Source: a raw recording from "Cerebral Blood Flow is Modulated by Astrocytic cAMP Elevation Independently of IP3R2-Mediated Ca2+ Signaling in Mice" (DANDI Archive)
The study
Astrocytes wrap the brain's blood vessels. The authors ask whether a rise in astrocyte cAMP changes vessel diameter, and whether that needs calcium release through the IP3 receptor type 2 (IP3R2). bPAC, a bacterial enzyme that makes cAMP under blue light, was expressed in mouse cortical astrocytes by AAV.

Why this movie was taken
It is one of many recordings in IP3R2 knockout and wild-type mice given the same light pulse; it was not chosen for what it shows. An awake male IP3R2 knockout, 15 weeks, is filmed over somatosensory cortex with a one-photon macroscope. Left: fluorescence of Pink Flamindo in astrocytes (brighter when cAMP rises); vessels are dark and single cells are not resolved. Right: smoothed brightness change from the first 18 s, -12% (black) to +12% (white), mid-grey none. Blue light is on from 18.9 to 19.9 s; an even flash then is light leaking into the camera. The clip is an excerpt (raw frames 231-830 of 1600), 4 frames averaged, about 0.8 s per frame, 0 to 119.2 s. Blood volume, movement and bleaching also alter brightness; motion and bleaching are uncorrected. Scale not recorded.

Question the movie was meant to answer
In a mouse lacking IP3R2, does the astrocyte cAMP signal change after the blue-light pulse, and if so when, where and for how long?

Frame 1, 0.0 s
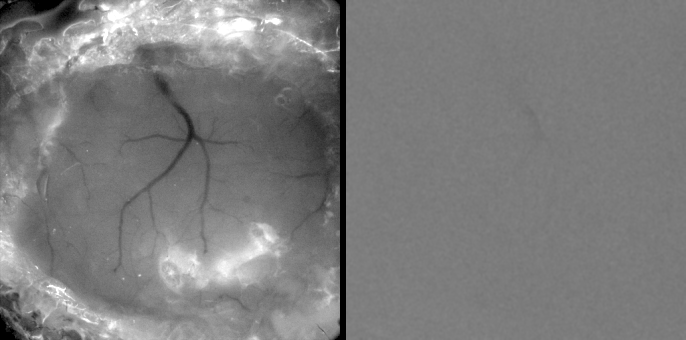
Astrocytes in the somatosensory cortex of this awake mouse tile the tissue and send endfeet onto its vessels, placing them between neurons, which set energy demand, and the muscular vessel walls that control blood flow. Astrocytes normally make cAMP when receptors such as those for noradrenaline activate their adenylyl cyclases, and phosphodiesterases break it down. Here bPAC should make cAMP directly under blue light, bypassing those receptors. Because IP3R2, the main route for calcium release from astrocyte stores, is missing, the pulse asks whether cAMP still rises without it and how long the rise lasts.

The astrocytes are now at rest, before the pulse. Pink Flamindo gives a diffuse glow pooled from many cells, crossed by a branching surface vessel that is dark because blood carries no sensor and absorbs light; its pattern alone does not establish whether it is an artery or a vein. The tissue sits almost uniformly at its baseline level, partly by definition, since this frame belongs to the reference period. A very faint dimming follows the main trunk and its fork, probably from a slightly fuller vessel or a small movement of the brain rather than a local fall in cAMP.

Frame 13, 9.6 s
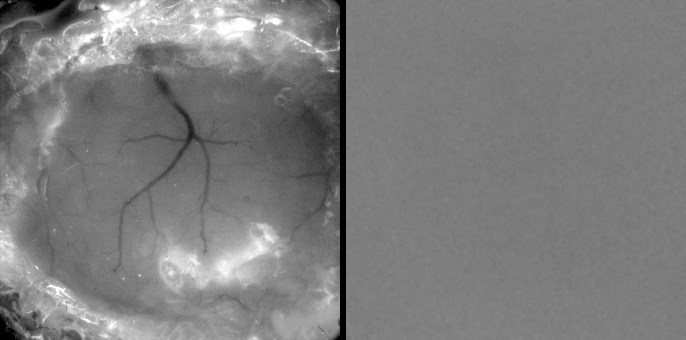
The astrocytes show no sustained cAMP change before the pulse: Pink Flamindo stays within about a percent of baseline across the cortex and is back to an even level now. With bPAC in the dark there is no sign of cAMP building up, although this reference period defines zero, so the frames cannot reveal how much cAMP the cells hold at rest.

What does fluctuate is probably the blood supply. The main vessel's trunk and fork, faintly dim at the start, turn slightly brighter than baseline near 4.8 s, dim again near 8 s and then fade into the background, while the surrounding tissue brightens and dims weakly in step. This reversal fits the earlier reading of changing vessel filling or slight brain movement rather than local cAMP. In awake mice, cortical arteries are known to widen and narrow spontaneously about every ten seconds, but one swing cannot establish such a rhythm here. Any response to the pulse must outlast and exceed these small swings.

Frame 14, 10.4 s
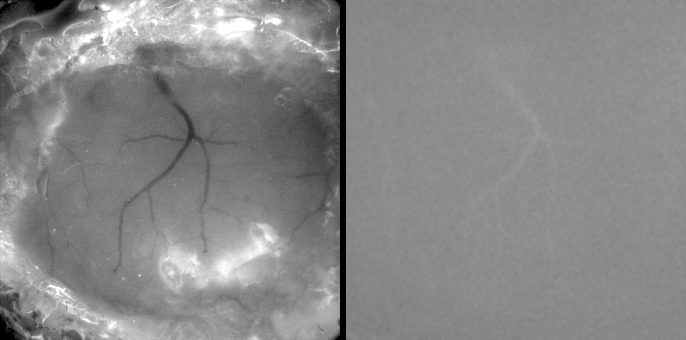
The astrocytes are still unstimulated, since bPAC stays dark for another eight seconds, and nothing here points to a cAMP rise. Pink Flamindo fluorescence steps up by roughly one to two percent within a single frame, almost equally across the cortex and the non-cortical rim around it. A cAMP signal should be confined to tissue whose astrocytes carry the sensor, so this shared step more likely reflects a change in illumination or focus, or a small movement of the head.

The main vessel's trunk and fork brighten about half a percent more than the tissue beside them, reversing the dimming near 8 s. Stray light alone should add only about a tenth to two tenths of a percent there, because the vessel is only modestly darker than its surroundings. A brief fall in absorbing blood is therefore more likely, although the vessel's width has not clearly changed in this frame. The pre-pulse background is a little noisier than the one percent noted earlier.

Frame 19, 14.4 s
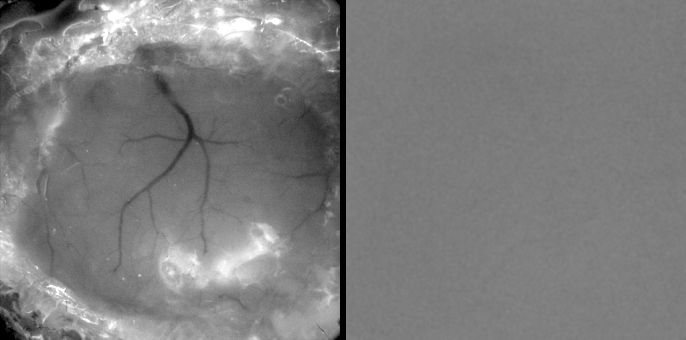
The astrocytes still show no sustained cAMP change before the pulse. The one to two percent brightening drains away over about three seconds, evenly across cortex and the rim outside it, leaving the field at or just below baseline by 14.4 s. A signal shared with the rim and reversing this smoothly is better explained by illumination, focus or movement than by astrocytes making and then breaking down cAMP.

The main vessel follows a slightly different course. Its trunk and fork stand out as strongly at 12.0 s as at 10.4 s, although the surrounding tissue is already dimming, then fade at 12.8 s and are gone by 13.6 s. That mismatch weakens stray light as the cause and favours a brief fall in the vessel's blood content. The trunk's bend is also about 4 to 6% narrower at 11.2 to 12.0 s and back to its usual width by 12.8 s. A second such brightening, following the one near 4.8 s, fits spontaneous changes in vessel tone, although a change this small is near the limit of what can be measured.

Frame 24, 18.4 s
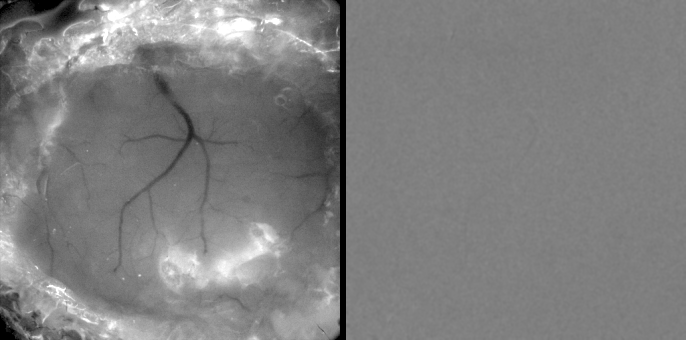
The astrocytes reach the pulse with no sustained cAMP change: bPAC is still in the dark at 18.4 s, and Pink Flamindo is back within about a percent of baseline across the cortex.

The vessel tree goes through another swing. Its trunk and fork darken at 15.2 and 16.0 s while the surrounding tissue sits slightly below baseline, then both recover by 16.8 s and slightly overshoot at 17.6 s. Dimming near 0, 8 and 15-16 s, with brightening near 4.8 and 12 s between, now suggests a cycle of roughly eight seconds. That strengthens the case for spontaneous changes in vessel tone, known in awake cortex, with a fuller vessel absorbing more light. Two cycles remain thin evidence, and no change in width is visible. The very faint, thin dark line left along the trunk's bend at 18.4 s could equally come from a small sideways shift of the brain.

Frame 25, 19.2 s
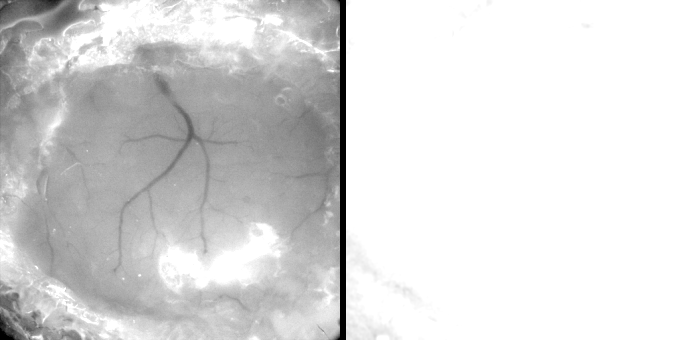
BPAC in the astrocytes is now receiving its blue light, so cAMP synthesis should be starting. In other work, blue light absorbed by bPAC's flavin switches on its cyclase within a fraction of a second, and activity outlasts the light by roughly ten to twenty seconds. The enzyme needs no IP3R2 for this step, so the knockout should not prevent it.

These frames cannot show that cAMP yet. The whole field jumps past +12% within one frame, including the dark vessels and the non-cortical rim, as expected from pulse light reaching the camera; only part of the rim beyond the cortex stays slightly lower. Any early Pink Flamindo rise is hidden beneath it.

The main vessel and its branches keep their course, with no obvious change in width; their weaker contrast comes from the added light, not from lost blood. The test is what remains in the cortex once the light goes off.

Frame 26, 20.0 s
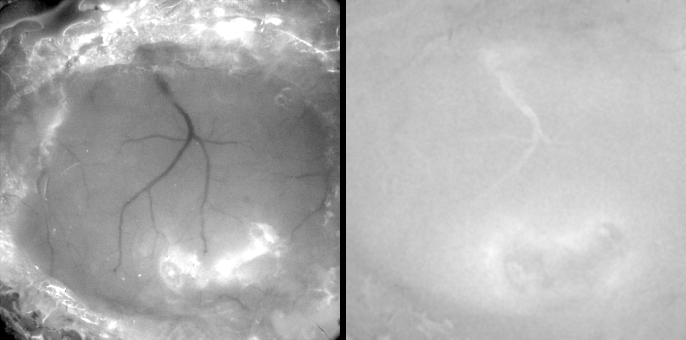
The astrocytes' bPAC has just lost its light, but in other work the enzyme keeps making cAMP for several seconds in the dark, so cAMP could be building up now. This frame does not yet prove it. The field falls from beyond +12% to roughly +7% in cortex, yet the rim outside it is still raised by about +5 to 6%. A shared excess just as the pulse ends probably still contains some pulse light, averaged into this frame.

The most suggestive place is the tissue bordering the very bright patch, which stands near +9 to 10%, above the rest of the cortex. Stray light alone should add proportionally less where baseline is high, so stronger bPAC and sensor expression, with an early cAMP rise, is possible; fluorescence excited by the pulse itself is another. The patch's core rises less than its border, perhaps because its sensor is saturated or its tissue is unresponsive.

The main vessel's trunk and fork also stand out, partly as residual light over dark blood would predict. The trunk's bend, however, measures about 9% narrower than before the pulse, so a brief constriction may add to the brightening.

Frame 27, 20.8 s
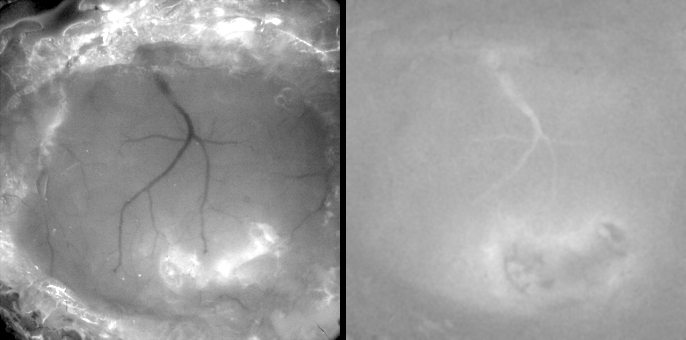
The astrocytes near the bright patch now give the best candidate for a cAMP rise. With the light off for about a second, the cortex falls to roughly +4 to 5% and the rim to about +2 to 3%, but tissue bordering the patch holds near +7%. The shared drop is too general to be cAMP breakdown and is mostly leftover pulse light disappearing. The local excess that remains would fit bPAC still making cAMP where expression is strong, without IP3R2. Other mApple-based sensors can brighten transiently after blue light itself [PMC4846379]; Pink Flamindo alone showed little such increase in cultured cells [PMC5544736], which makes that less likely but does not exclude it here, so persistence must decide.

The vessel's trunk, fork and finer branches now stand out more clearly although the leftover light has fallen, so that light cannot be the whole explanation. Less blood in the vessel is plausible, and the trunk's bend still measures about 7% narrower than before the pulse. Brightening near 4.8 and 12 s predicts another swing about now, so this small constriction cannot yet be credited to cAMP.

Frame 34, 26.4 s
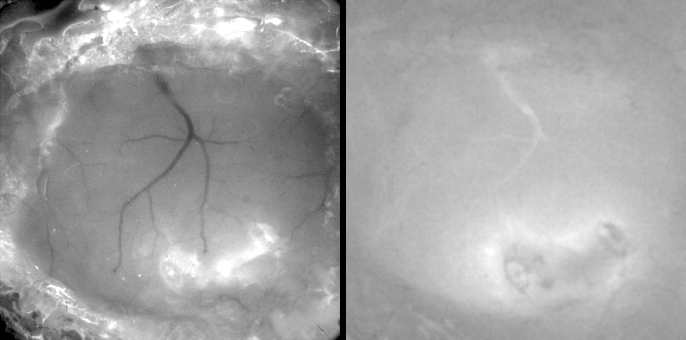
The astrocytes now probably hold raised cAMP, made by bPAC without IP3R2. By 22.4 s the rim has fallen to about +1%, so most leftover pulse light is gone, yet Pink Flamindo stays near +2 to 4% across the cortex and +7% beside the bright patch. The further climb to about +5 to 6% in cortex and +9 to 10% at the patch's border by 26.4 s is mostly shared with the rim, which regains about 2%, and should not be read as new synthesis. What belongs to the tissue is its excess over the rim, which holds and grows only slightly over these six seconds. That persistence argues against lingering light and fits bPAC's known slow shut-off.

The main vessel's trunk and fork lose their excess brightness by 22.4 s and regain it at 24.8 to 26.4 s, with a small sideways movement of the brain at 25.6 s. The trunk's bend behaves differently: it stays bright throughout and about 5 to 8% narrower than before the pulse. A similar dip lasted about a second and a half near 12 s, so this longer one may be a constriction linked to the pulse, to arousal or to ordinary tone changes.

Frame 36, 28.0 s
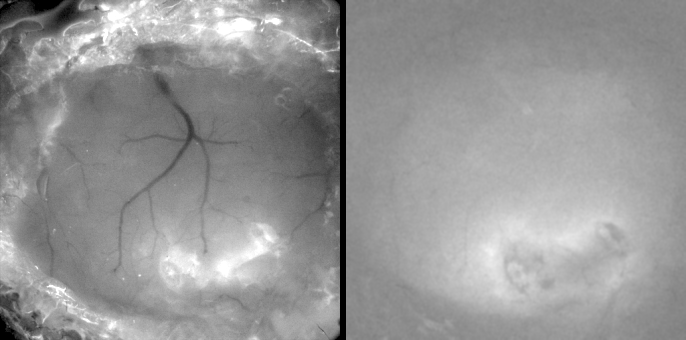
The astrocytes bordering the bright patch still hold the strongest probable cAMP rise, eight seconds after the pulse: Pink Flamindo there stays near +8% while most of the cortex slips from about +5 or 6% to +3 to 5%. The rim drops by one or two percent over the same 1.6 s, so most of this loss is shared and should not be read as phosphodiesterases clearing cAMP. The cortex's excess over the rim is, if anything, at its largest so far. That excess fades with distance from the patch, which fits stronger bPAC and sensor expression there, though scattered light from the patch could broaden the gradient.

The main vessel loses its excess brightness along trunk and fork, leaving only a small spot near the bend. That spot marks the segment that has been narrower since the pulse and is now about 4% below its starting width, so the local constriction is easing. With the rest of the tree back at background, a small brain movement is a weaker explanation, but whether cAMP caused the constriction is unproven.

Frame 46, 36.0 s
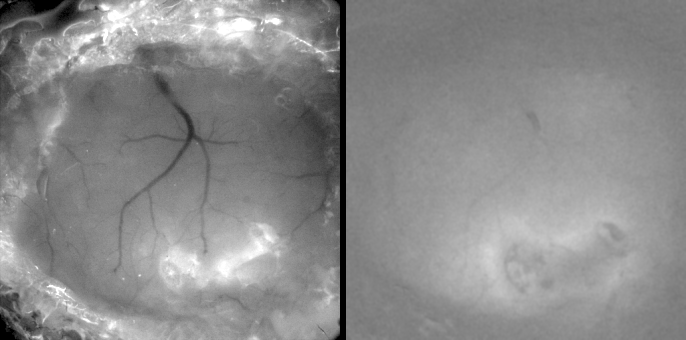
The astrocytes still appear to hold raised cAMP sixteen seconds after the pulse, without IP3R2. Pink Flamindo is near +1 to 3% over the cortex and about +6% beside the bright patch, while the upper rim sinks just below baseline. Most of the fall since 28 s is shared with the rim, but the border's lead over nearby cortex shrinks from a little over 3% to under 3%. That is a first, small sign that phosphodiesterases are starting to outpace bPAC, which in other work shuts off slowly.

The main vessel swings again: trunk and fork are faintly dark at 32.0 s, bright at 33.6 to 34.4 s and faintly dark at 36.0 s, much like the swings before the pulse. The trunk's bend does something else. It returns to its starting width near 32 s and by 35 to 36 s is about 4 to 5% wider, which is the dark sliver now visible there. Both edges of that segment begin to move outward, so local dilation is a better explanation than a sideways brain shift. Whether raised astrocyte cAMP drives it cannot be told from one segment.

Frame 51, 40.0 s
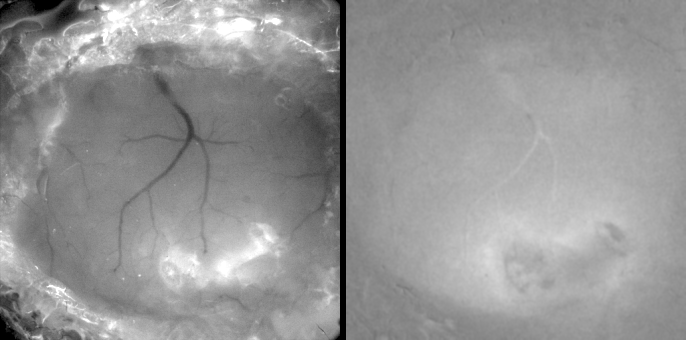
The astrocytes still show probable raised cAMP twenty seconds after the pulse, but it is slowly declining. Pink Flamindo swings with the whole field, ending at about +3 to 5% over cortex and near +7% beside the bright patch at 40.0 s. The upper rim climbs above baseline at that moment too, so this last rise is a shared change, and fresh relief-like edges in the rim point to a small movement. Beneath it, the border's lead over nearby cortex slips to a little over 2%, about two thirds of its peak, as expected if phosphodiesterases are overtaking a bPAC that is shutting off.

The main vessel makes another swing: its branches are faintly dark at 36.8 s, the fork begins to brighten at 39.2 s, and fork and both branches stand out at 40.0 s. Differently angled branches brighten without obvious dark partners, which favours less absorbing blood over a purely sideways shift. Bright peaks recur every five to nine seconds before and after the pulse. The trunk's bend stays a few percent wider than before the pulse even as the branches empty, so it is dilating on its own rather than following the tree.

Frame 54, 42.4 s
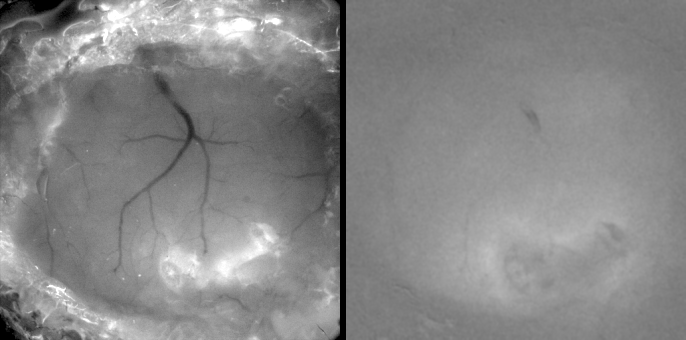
The astrocytes still hold a probable cAMP rise beside the bright patch, where Pink Flamindo remains near +4 to 5%, but over the rest of the cortex it slips to about +1 to 2%. The rim falls by a similar amount over these 2.4 s, to just below baseline, so most of this step is a shared illumination, focus or movement change rather than phosphodiesterases clearing cAMP. The border's lead over nearby cortex changes only slightly, to about 2%, continuing its slow decline.

The main vessel ends its bright swing, with fork and branches fading unevenly and just below background by 42.4 s, as if refilling. Meanwhile the trunk's bend dilates further, from a few percent to about 10% wider than before the pulse, and the dark spot there lengthens into a sliver. The trunk above it and the branches below it do not widen, which rules out a change of focus and makes a brain shift unlikely. This local relaxation of the vessel wall begins while astrocyte cAMP is still raised, but one segment in one recording cannot show that cAMP causes it.

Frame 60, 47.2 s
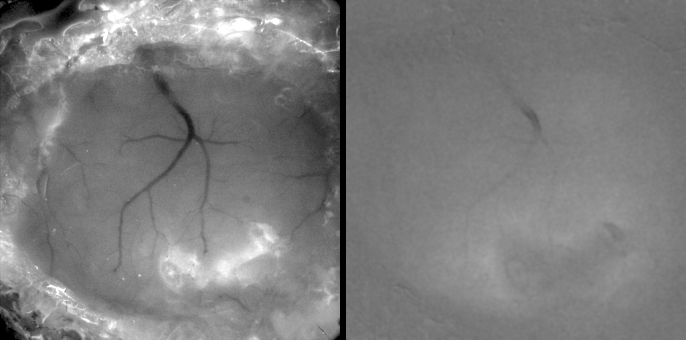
The astrocytes beside the bright patch are now probably losing cAMP clearly, about 27 s after the pulse. Pink Flamindo there falls from about +4 to 5% to roughly +2%, while most of the cortex returns close to baseline. The rim also sinks below baseline, so much of the drop is shared. The border's lead over nearby cortex nevertheless falls from about 2% to just over 1%, less than half its peak, as expected if bPAC has shut off and phosphodiesterases are clearing cAMP, though extra blood would also dim it.

The main vessel is probably fuller. Trunk, fork and branches darken at 43.2 s, nearly fade by 44.8 s, then darken again through 47.2 s. Through this waxing and waning the trunk's bend stays dark and roughly 11 to 13% wider than before the pulse, with both of its edges moved outward. That is a sustained local dilation rather than another swing of the whole tree or a sideways shift. Its timing, growing as cAMP falls, leaves a delayed effect of astrocyte signalling possible but unproven.

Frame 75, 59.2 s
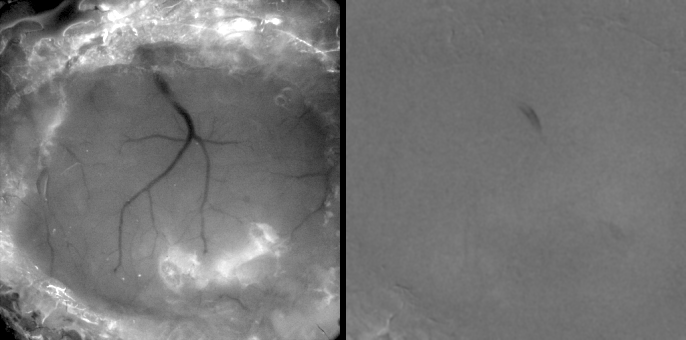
The astrocytes have probably cleared most of their extra cAMP by 59.2 s, about 39 s after the pulse. Pink Flamindo's advantage beside the bright patch is still visible at 49.6 to 52.8 s, is almost gone by 54 to 55 s and has vanished at 59.2 s. Loss of that regional difference strengthens the clearance suggested at 47.2 s: uniform dimming or bleaching would lower the whole field without erasing it. Mid-cortex still sits about 1% above the upper rim, so some cAMP may remain. Phosphodiesterases outpacing a bPAC that has shut off would explain the decline. The brightening at 51.2 s spans cortex and rim and reverses within 1.6 s, so it is not renewed cAMP synthesis.

The main vessel keeps swinging, dark at 49.6 s, bright at 51.2 s and faintly bright at 57.6 s, which favours ongoing spontaneous tone changes. The trunk's bend stays wider throughout, by about 8 to 12% until 58 s and about 16% at 59.2 s. The trunk above and branches below keep their width, so this is a local dilation that outlasts several swings, not a slow tissue shift.

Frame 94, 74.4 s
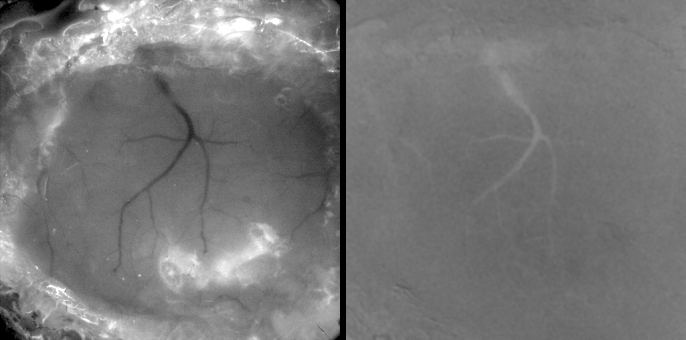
The astrocytes show no renewed cAMP rise between 59.2 and 74.4 s. Pink Flamindo stays mostly 1 to 2% below baseline, and mid-cortex loses its last 1% lead over the upper rim by about 68 to 70 s, so clearance seems complete some 50 s after the pulse. From 69.6 s the tissue beside the bright patch, once the strongest responder, is slightly darker than its surroundings. The small undershoot need not mean cAMP below resting level: bleaching, more blood in that tissue or a recovering sensor could produce it.

The main vessel's bend reaches its widest, about 15 to 17% above its starting width, at 60 to 63 s, then shrinks to about 3% by 70 to 74 s as the dark sliver fades. The local dilation therefore lasted roughly half a minute and outlived most of the cAMP signal. As it ends, trunk and branches brighten, clearly at 72.8 to 74.4 s, together with a separate small vessel. Upper cortex and rim brighten only slightly, too little for stray light to explain it, and the branches measure about 2 to 3% narrower. Brief shared constriction is likely, but coming 55 s after the pulse it is weak evidence for a cAMP effect.

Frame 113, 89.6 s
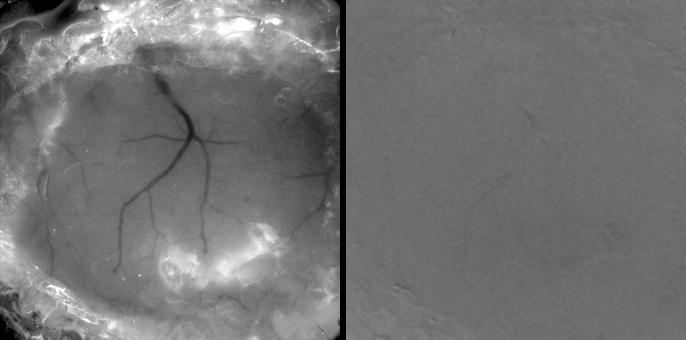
The astrocytes show no second cAMP rise up to 89.6 s, about 70 s after the pulse. Pink Flamindo stays roughly 1 to 2% below baseline, and the tissue beside the bright patch, the strongest earlier responder, remains level with or slightly below nearby cortex. This fits bPAC having shut off and phosphodiesterases having removed the extra cAMP. The small deficit does not deepen clearly, so bleaching or extra blood remains as plausible as cAMP below its resting level.

The main vessel's brightening ends by 76.8 s, returns at 80.8 to 81.6 s, when upper cortex and rim brighten briefly too, and shows faintly once more at 88.0 s before a branch turns slightly dark at 89.6 s. The loss of blood content suggested at 74.4 s was therefore brief, like the swings before it. The dark mark at the trunk's bend reappears faintly by 76.8 s and is distinct at 89.6 s, but that segment is now only about 1 to 5% wider than before the pulse, so the large local dilation has ended.

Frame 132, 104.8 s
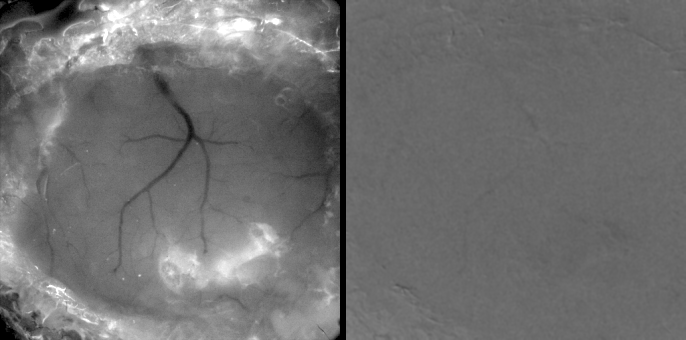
The astrocytes show no new cAMP rise by 104.8 s, about 85 s after the pulse. Pink Flamindo stays roughly 1 to 3% below baseline, and the tissue beside the bright patch never regains its earlier advantage, so the extra cAMP appears to have stayed cleared. Dimming at 100.0 and 104.8 s, with partial recovery at 102.4 s between them, also includes the rim. That points to illumination, focus or movement on top of probable bleaching, not to cAMP falling below rest.

The main vessel keeps swinging: its fork brightens at 92.0, 96.0 to 96.8 and 102.4 s, and its bend darkens near 93.6, 100.0 and 104.8 s. Alternating emptying and refilling, roughly every five seconds, fits spontaneous tone changes like those before the pulse, though brain motion could contribute. The bend brightens together with the fork at 96 to 97 s and now stays within a few percent of its starting width. It has rejoined the rest of the tree after its earlier local dilation.

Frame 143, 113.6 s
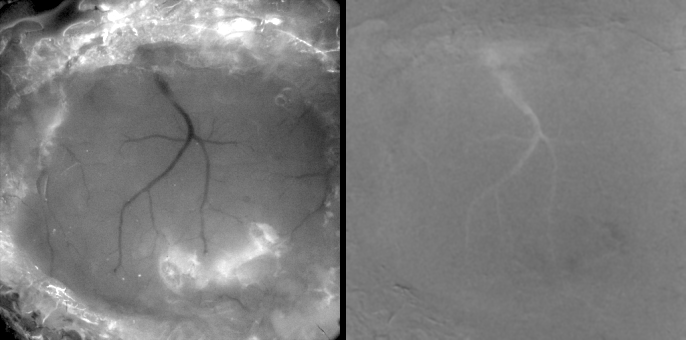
The astrocytes show no credible second cAMP rise, 94 s after the pulse. Pink Flamindo stays about 2% below baseline until 112.8 s, then returns near baseline over much of the upper cortex at 113.6 s. The rim brightens too, while the tissue beside the bright patch, the strongest earlier responder, stays darkest. Renewed bPAC-driven cAMP should favour that tissue, so this shared step probably reflects illumination, stray light or movement.

The main vessel's fork brightens weakly at 106.4 and 110.4 s, continuing its small swings. At 113.6 s the trunk, fork and all main branches, plus a separate small vessel, brighten together, the upper trunk reaching roughly +3%. Added light would raise the vessels only slightly more than the tissue, far less than seen, and defocus should blur them wider; instead the trunk measures about 4% and its bend about 8% narrower in this frame. A brief loss of blood is therefore likely. It could be arterial constriction or, if this is a vein, the quick emptying that draining veins show when mice start to move [PMC11931294]. A delayed vascular effect of cAMP is unsupported.

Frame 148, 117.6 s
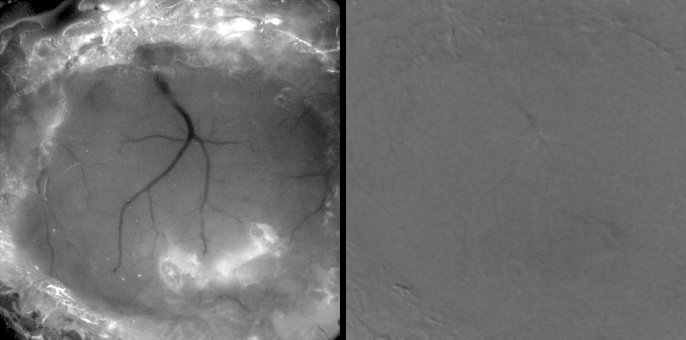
The astrocytes end this interval with no second cAMP rise, 98 s after the pulse. Pink Flamindo drops back to about 2% below baseline across cortex and rim, and the tissue beside the bright patch, the strongest earlier responder, gains no advantage. The near-baseline level at 113.6 s was therefore a brief shared fluctuation, and the extra cAMP appears to have stayed cleared since about 70 s.

The main vessel recovers more slowly. Trunk, fork and branches still stand out clearly at 114.4 s, when tissue and rim have already dimmed, then fade through 116.0 s and reach background by 116.8 s. This lag makes stray light a poor explanation and favours gradual refilling after a short constriction. The small narrowing seen at 113.6 s fits that: the bend is near its starting width by 114.4 s and the trunk by 115.2 to 116.0 s. The dark sliver at the bend returns at 116.8 s, when that segment measures about 5% wider, as if it refills slightly past its resting width; faint bright edges near the fork leave a small brain shift possible. Spontaneous tone changes remain the likeliest cause.

